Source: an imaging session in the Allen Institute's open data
# Somatostatin cells in a field of moving dots: mostly suppressed by the surround in V1, divided over coherence beyond it

Somatostatin (SST) interneurons are usually cast as the cells that like big stimuli. They pool excitation from a wide stretch of visual cortex and inhibit the dendrites of pyramidal cells, and so are thought to explain why a large pattern drives the cortex less well than a small one. In this mouse, two thirds of the dot-driven SST cells in primary visual cortex were themselves suppressed. They responded strongly to a small patch of moving dots, and the typical one lost three quarters of that response when the rest of the screen filled with dots too.

Beyond primary cortex, the same cell class took opposite sides in two areas. In one, SST cells doubled their response when all the dots moved together. In the other, they responded most when the dots were in disorder. The two groups also changed in opposite directions when the mouse made sudden movements.

## The circuit and the experiment

Calcium signals were imaged for 69 minutes in a four-month-old male mouse with GCaMP6f in its SST cells. Four areas were recorded at once, each at two depths between 110 and 200 µm, in upper layer 2/3. They were primary visual cortex (V1) and the posteromedial (PM), lateromedial (LM) and rostrolateral (RL) higher areas. The mouse had no task. It was head-fixed on a wheel and walked in fits and starts, at a median of about 4 cm/s.

The mouse first saw small gratings that mapped receptive fields, then two minutes each of full-screen gratings, grey and black. The main experiment was 2,024 one-second showings of bright moving dots on black, half a second apart. The dots formed a central patch about six dot-widths across, or a uniform field filling the screen, or the patch inside a surround moving another way. Coherence, the share of dots moving together, was 100%, 60% or occasionally 0%, and the same in patch and surround.

There were 101 distinct cells. Responses below are average percentage rises in fluorescence (ΔF/F), and 68 cells gave at least 10% to some class of dots: 20 of 27 in V1, 24 of 33 in PM, 17 of 21 in LM and 7 of 20 in RL. The findings concern these 68. A cell is said to prefer something when the difference beats time-shifted trials at about p < 0.001. Receptive fields were about 17° wide in V1, 30° in LM and the few mappable PM cells, and 42° in RL, uncorrected for the size of the probe.

## The surround suppresses most SST cells in V1

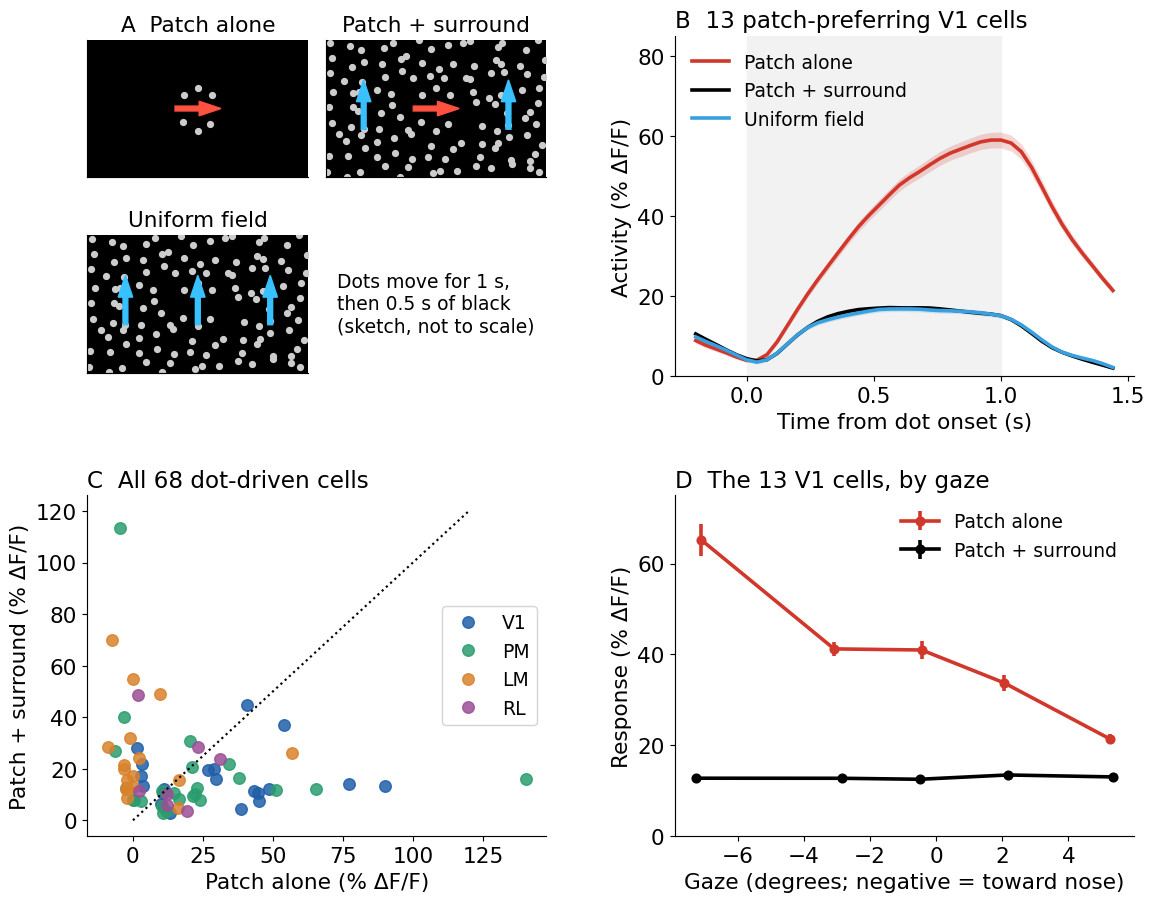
Thirteen of the 20 V1 cells preferred the patch alone to the same patch with a surround. Their mean response fell from 42% to 13% (panel B). Their median loss was 75%, with a range of 27% to 88%. Across all 20 cells, the mean response fell by nearly half. In PM, 14 of 24 cells preferred the patch, and their median loss was 56%.

The V1 suppression was present by 100 to 150 ms after the dots appeared, almost as soon as the response itself. The pupil did not begin to constrict until about 300 ms, so it cannot have started the effect. The loss was 75% in trials not used to pick the cells. It stayed between 66% and 77% in slow and fast walking, in both halves of the hour, and with heavier subtraction of the glow from surrounding processes.

A screen full of dots is brighter than a patch, so some suppression may begin in the retina. Gratings, which leave mean brightness unchanged, suggest that this is not the whole story. Twelve of the same 13 cells responded more to a small grating on their receptive field than to a full-screen one, typically threefold in the first third of a second. That comparison is rough, because it spans separate blocks. Nor were the cells indifferent to large stimuli: over a whole second, full-screen gratings drove them to a mean of 63%.

The classic account holds that SST cells show little surround suppression (Adesnik et al., 2012). Later work found that they are suppressed when the stimulus is well centred on their receptive field (Dipoppa et al., 2018), and this session extends that result to moving dots. The likely mechanism is loss of excitation. SST cells draw much of their drive from nearby pyramidal cells, so if the surround quiets those cells, the SST cells among them should fall quiet too.

## A few degrees of gaze change how suppressed a cell appears

The mouse supplied its own test of centring. At its usual gaze, the V1 receptive fields lay about 6° behind and 8° below the middle of the screen. Turning the eye toward the nose carried them onto the patch.

Across a 12° range of gaze, the patch response of the 13 cells tripled, from 21% to 65% (panel D). Their response to patch plus surround stayed near 13% throughout. The very same cells therefore appeared 39% suppressed at one eye position and about 80% suppressed at another. Walking speed and pupil size explained little of this.

The LM cells lay at the far end of this relation. Nearly all their receptive fields sat more than 20° from the middle of the screen, and 14 of 17 preferred the whole screen, on average giving nothing to the patch. They look like textbook SST cells, but their position could be enough to explain it. One possible reconciliation is that a large stimulus recruits SST cells across a broad territory while lowering their activity at its centre.

Position may not explain everything. Four V1 cells strongly preferred the whole screen and barely answered the patch even at favourable gaze. Their fields, three of them only faintly mapped, lay about as far off centre as those of several suppressed cells. These exceptions could be a different SST subtype, or cells driven mainly by brightness.

## Some V1 cells favour conflicting motion, others agreement

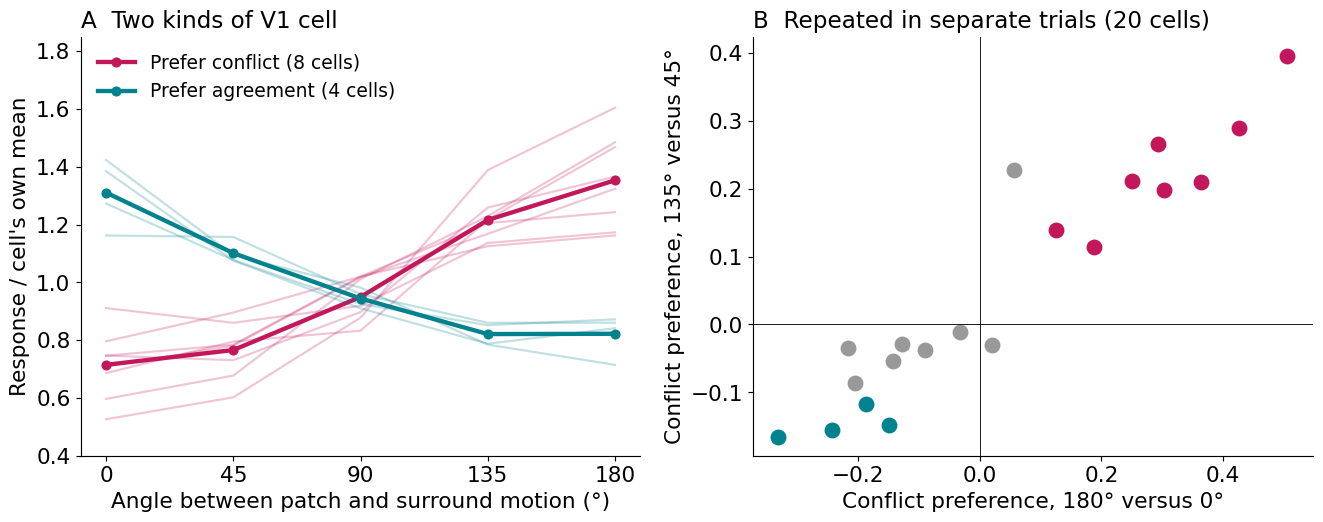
On average, the V1 population hardly cared whether patch and surround moved the same way. It gave 16% when they agreed and 18% when they were opposed. That flat average hid two opposite behaviours.

Eight of the 20 cells preferred conflict. Their responses grew with the angle between the two motions, and opposed motion drove them a median of 1.8 times as strongly as uniform motion. Four cells preferred agreement and fell to 0.65 of their uniform response when the motions were opposed. Most of the remaining eight leaned weakly toward agreement.

The preference was repeatable. Comparing 180° with 0° ranked the cells almost exactly as did comparing 135° with 45° in entirely separate trials (correlation 0.95). The second comparison has a motion border on both sides, so the mere presence of a border is not the cause. Such cells were scarcer elsewhere, with 5 of 24 in PM, 3 of 17 in LM and none in RL, although fields there were less well placed on the patch.

These were not general detectors of conflict. Nineteen of the 20 V1 cells were also tuned to the surround's direction, typically about twofold, and conflict cells showed their preference mainly for one or two of its four directions.

The two kinds were intermingled and occurred at both depths. Cells leaning the same way shared somewhat more of their trial-to-trial fluctuation than cells leaning opposite ways (correlation 0.16 against 0.10), although they were no closer together.

A plausible guess is that they sample different pyramidal partners. Conflict cells would listen to neurons that escape suppression when the surround moves differently. Agreement cells would pool similarly tuned neurons on both sides of the border. Only the second kind behaves as expected of a cell that suppresses uniform motion and lets a moving object stand out, and here it was the less common kind.

## PM cells favour order and RL cells favour disorder

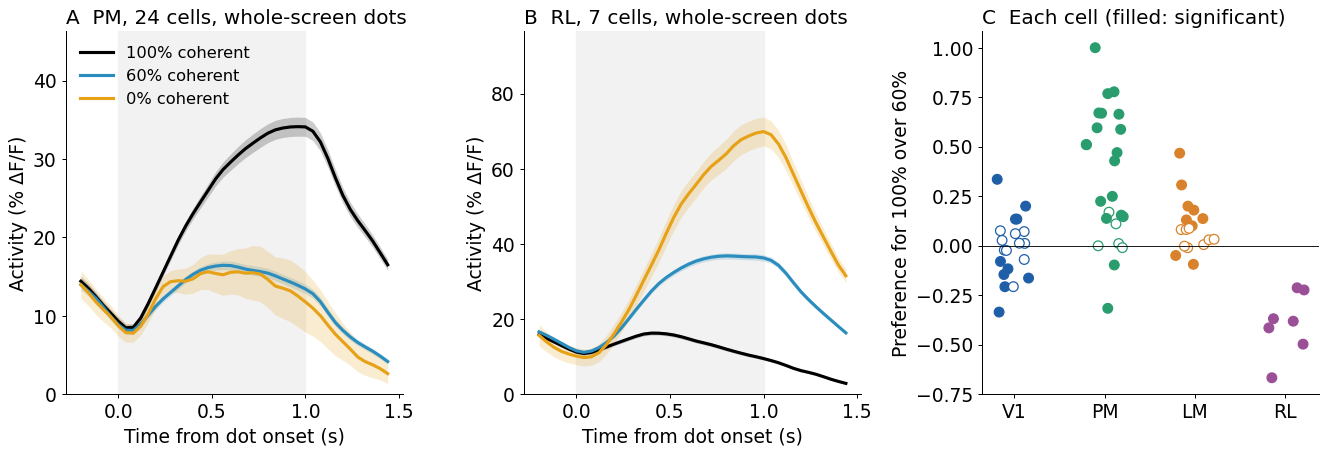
When dots filled the screen, 17 of 24 PM cells preferred 100% coherence to 60%, and only two preferred the reverse. The PM population gave 11% to incoherent dots, 11% at 60% coherence and 24% at full coherence. A clear majority of dots moving together thus did no more for the population than random motion.

RL cells did the opposite. All seven preferred the lower coherence, and their mean response fell from 45% for incoherent dots to 27% at 60% coherence and about 10% at full coherence. V1 was evenly divided, with four cells favouring coherence and six disfavouring it. LM leaned mildly toward coherence, seven cells to two.

In PM and RL the difference emerged 150 to 250 ms after onset, a little later than surround suppression in V1. It also seemed to need a large field. None of the 68 cells distinguished 100% from 60% coherence in the patch alone, though there were fewer such trials and many cells barely answered the patch. In the patch-preferring PM cells, a noisy surround removed 79% of the response and a fully coherent one only 48%.

Pupil size and walking speed were nearly identical at the two coherences. The PM and RL preferences kept their size in trials without rapid eye movements and in both halves of the hour. The mesh of SST processes around the cell bodies showed the same opposition, so it probably extends beyond the few cells sampled.

Excitatory populations in PM are known to be among the most responsive to coherent motion in mouse cortex (Sit and Goard, 2020), and PM's SST cells probably inherit that drive. RL is the surprise, since the same study found a moderate preference for coherence in its excitatory population. If that held in this mouse, SST inhibition in RL would lift just as motion became orderly. Alternatively, these RL cells may respond to the flicker or the many local directions that noise dots supply, and coherent flow may simply lack those features. Seven cells at one site cannot decide this.

## PM cells surge when the mouse flinches and shifts its gaze

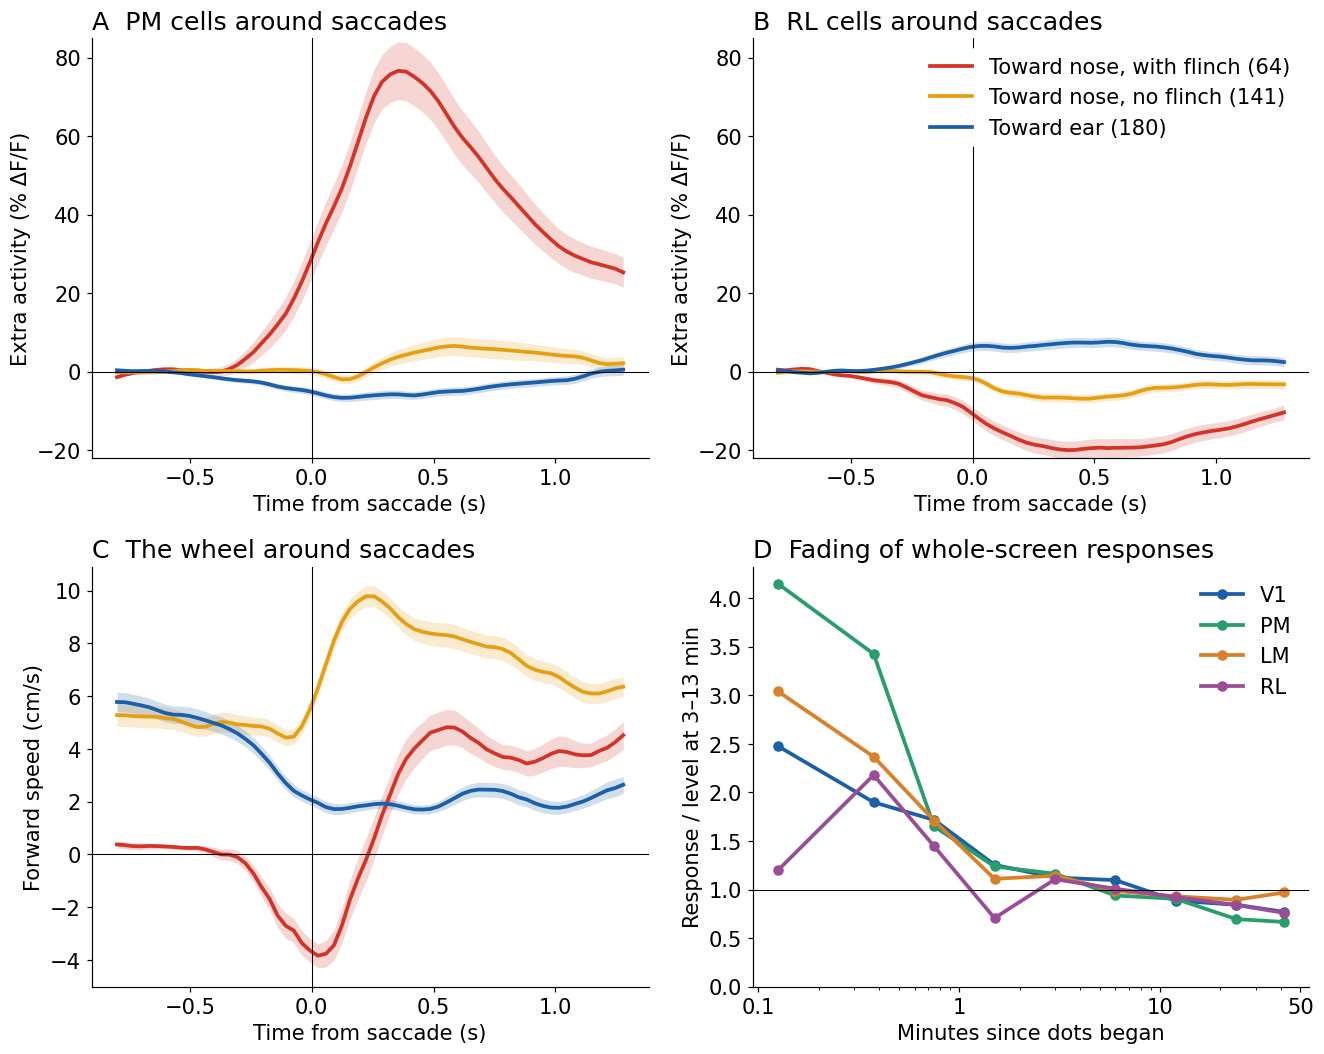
The eye made quick jumps, or saccades, of about 7°. During whole-screen dots, a saccade toward the nose added an average of 17 percentage points to that trial's PM response and took 7 from the RL response. A saccade toward the ear did the reverse, taking 4 from PM and adding 7 to RL. V1 and LM changed little. The body moved too, speeding up with saccades toward the nose and slowing with those toward the ear (panel C).

Most of the PM effect belonged to one kind of movement. On a tenth of whole-screen trials the mouse appeared to flinch, jerking the wheel backward by about 1 cm, usually from standstill. Half of these flinches began 0.1 to 0.3 s after the dots appeared. A saccade toward the nose added only 3 points to the PM response without a flinch. A flinch alone added 12, and the two together 45. PM activity rose about 0.2 s before the eye moved only when there was a flinch, which itself usually led the saccade (panels A and C). RL activity fell with or without one (panel B).

At its most extreme, the PM rise became a surge of more than 80% ΔF/F. Surges occurred on 64 of the 1,527 whole-screen trials after the first three minutes, 53 of them at full coherence. They accompanied 56% of trials with both a flinch and a saccade toward the nose, 11% with the flinch alone, 4% with the saccade alone and 1% with neither. On surge trials the PM response averaged 73%, against 19% on other fully coherent trials, while V1 and LM barely changed. Only one of 27 flinches during the lone patch brought a surge. This dependence on area and stimulus argues against brain movement or general arousal. Walking speed itself had little effect in V1, PM or LM, although RL responses were lower at higher speeds.

In other work, saccades in head-fixed mice accompany attempted head turns (Meyer et al., 2020), and the pulvinar nucleus of the thalamus sends V1 a direction-specific signal that precedes them (Miura and Scanziani, 2022). Ordinary saccades did little in PM here, so a better guess is that a startle or orienting signal amplifies the visual drive. The causal arrow could also run the other way, with an unusually strong response to sweeping motion prompting the flinch. The two began too close together to say which led.

## Responses fade over seconds, a minute and the hour

Over seconds, V1 and LM cells adapted to direction. Their responses were 14% and 16% smaller when the field repeated the previous trial's direction than when it turned by 90° or more. RL cells showed a similar but less certain drop, and PM cells none. RL cells were the most sensitive to a rest, responding twice as strongly to a whole screen of dots after a patch-only trial. The pupil was also 38% wider then, so extra light may contribute.

The largest change came in the first minute (panel D above). In the first 30 seconds, whole-screen responses were 3.9 times their later level in PM, 2.6 times in LM, 2.2 times in V1 and 1.5 times in RL. The excess decayed with time constants of roughly 25 s in PM, 40 s in LM and 60 s in V1. The dots followed two minutes of darkness, so light adaptation is one candidate. However, V1 and PM activity also roughly halved during the two minutes of gratings, which followed a grey screen. Habituation to a new stimulus probably contributes.

By the last ten minutes, whole-screen responses had lost a further third or so in V1, PM and RL, but only 5% in LM. The mouse had changed too, walking twice as fast and looking about 5° further toward the nose. Over successive thirds of the period, flinches numbered 73, 66 and 14, and PM surges 44, 14 and 6. On trials without a flinch or saccade, the PM loss was only 18%. At matched gaze and speed, the patch response held steady in PM, arguing against fading of the indicator there, but fell by 40% to 50% in V1. In RL, where resting fluorescence fell by 17%, drift of the image remains a possible cause.

## Neighbours fluctuate together but want different things

With stimulus and behaviour accounted for, cells in the same area fluctuated together from trial to trial, with a mean correlation of 0.23. Cells in different areas hardly did (0.04). PM was the most unified area (0.30) and V1 the least (0.13). Distance within an area mattered only modestly, with correlations of 0.28 for cells under 100 µm apart and 0.20 beyond 300 µm. This suggests a shared drive that spans hundreds of micrometres but is largely private to each area, or to each site's part of the visual field.

Preferences for size and coherence showed no detectable ordering by distance or depth in V1 or PM. The two most extreme PM cells make the point, lying only 25 µm apart sideways and 56 µm apart in depth. One ignored the patch and gave 10%, 56% and 171% to whole screens of rising coherence. Its neighbour gave about 140% to the patch and under 20% to any whole screen of dots. One RL cell was almost the mirror image of the first, giving 142%, 80% and 16% as coherence rose.

A few cells had yet another trigger. One in RL and two in PM gave a clear burst when the lone patch disappeared, rising by 13 to 37 points, but little or none when a whole screen of dots disappeared. Even their response to the end of a stimulus seems to be subject to the surround.

## What this adds up to

In this mouse, SST activity was no simple measure of how much of the visual field was stimulated. It depended on where a cell's receptive field lay, on how centre and surround moved relative to each other, and on the cortical area. The simplest interpretation is that each SST cell reflects a selected set of excitatory inputs and returns correspondingly selective inhibition. That remains an inference, since no pyramidal cells were recorded. Each area was also sampled at one site, so the contrast between PM and RL could partly reflect the parts of the visual field those sites served.

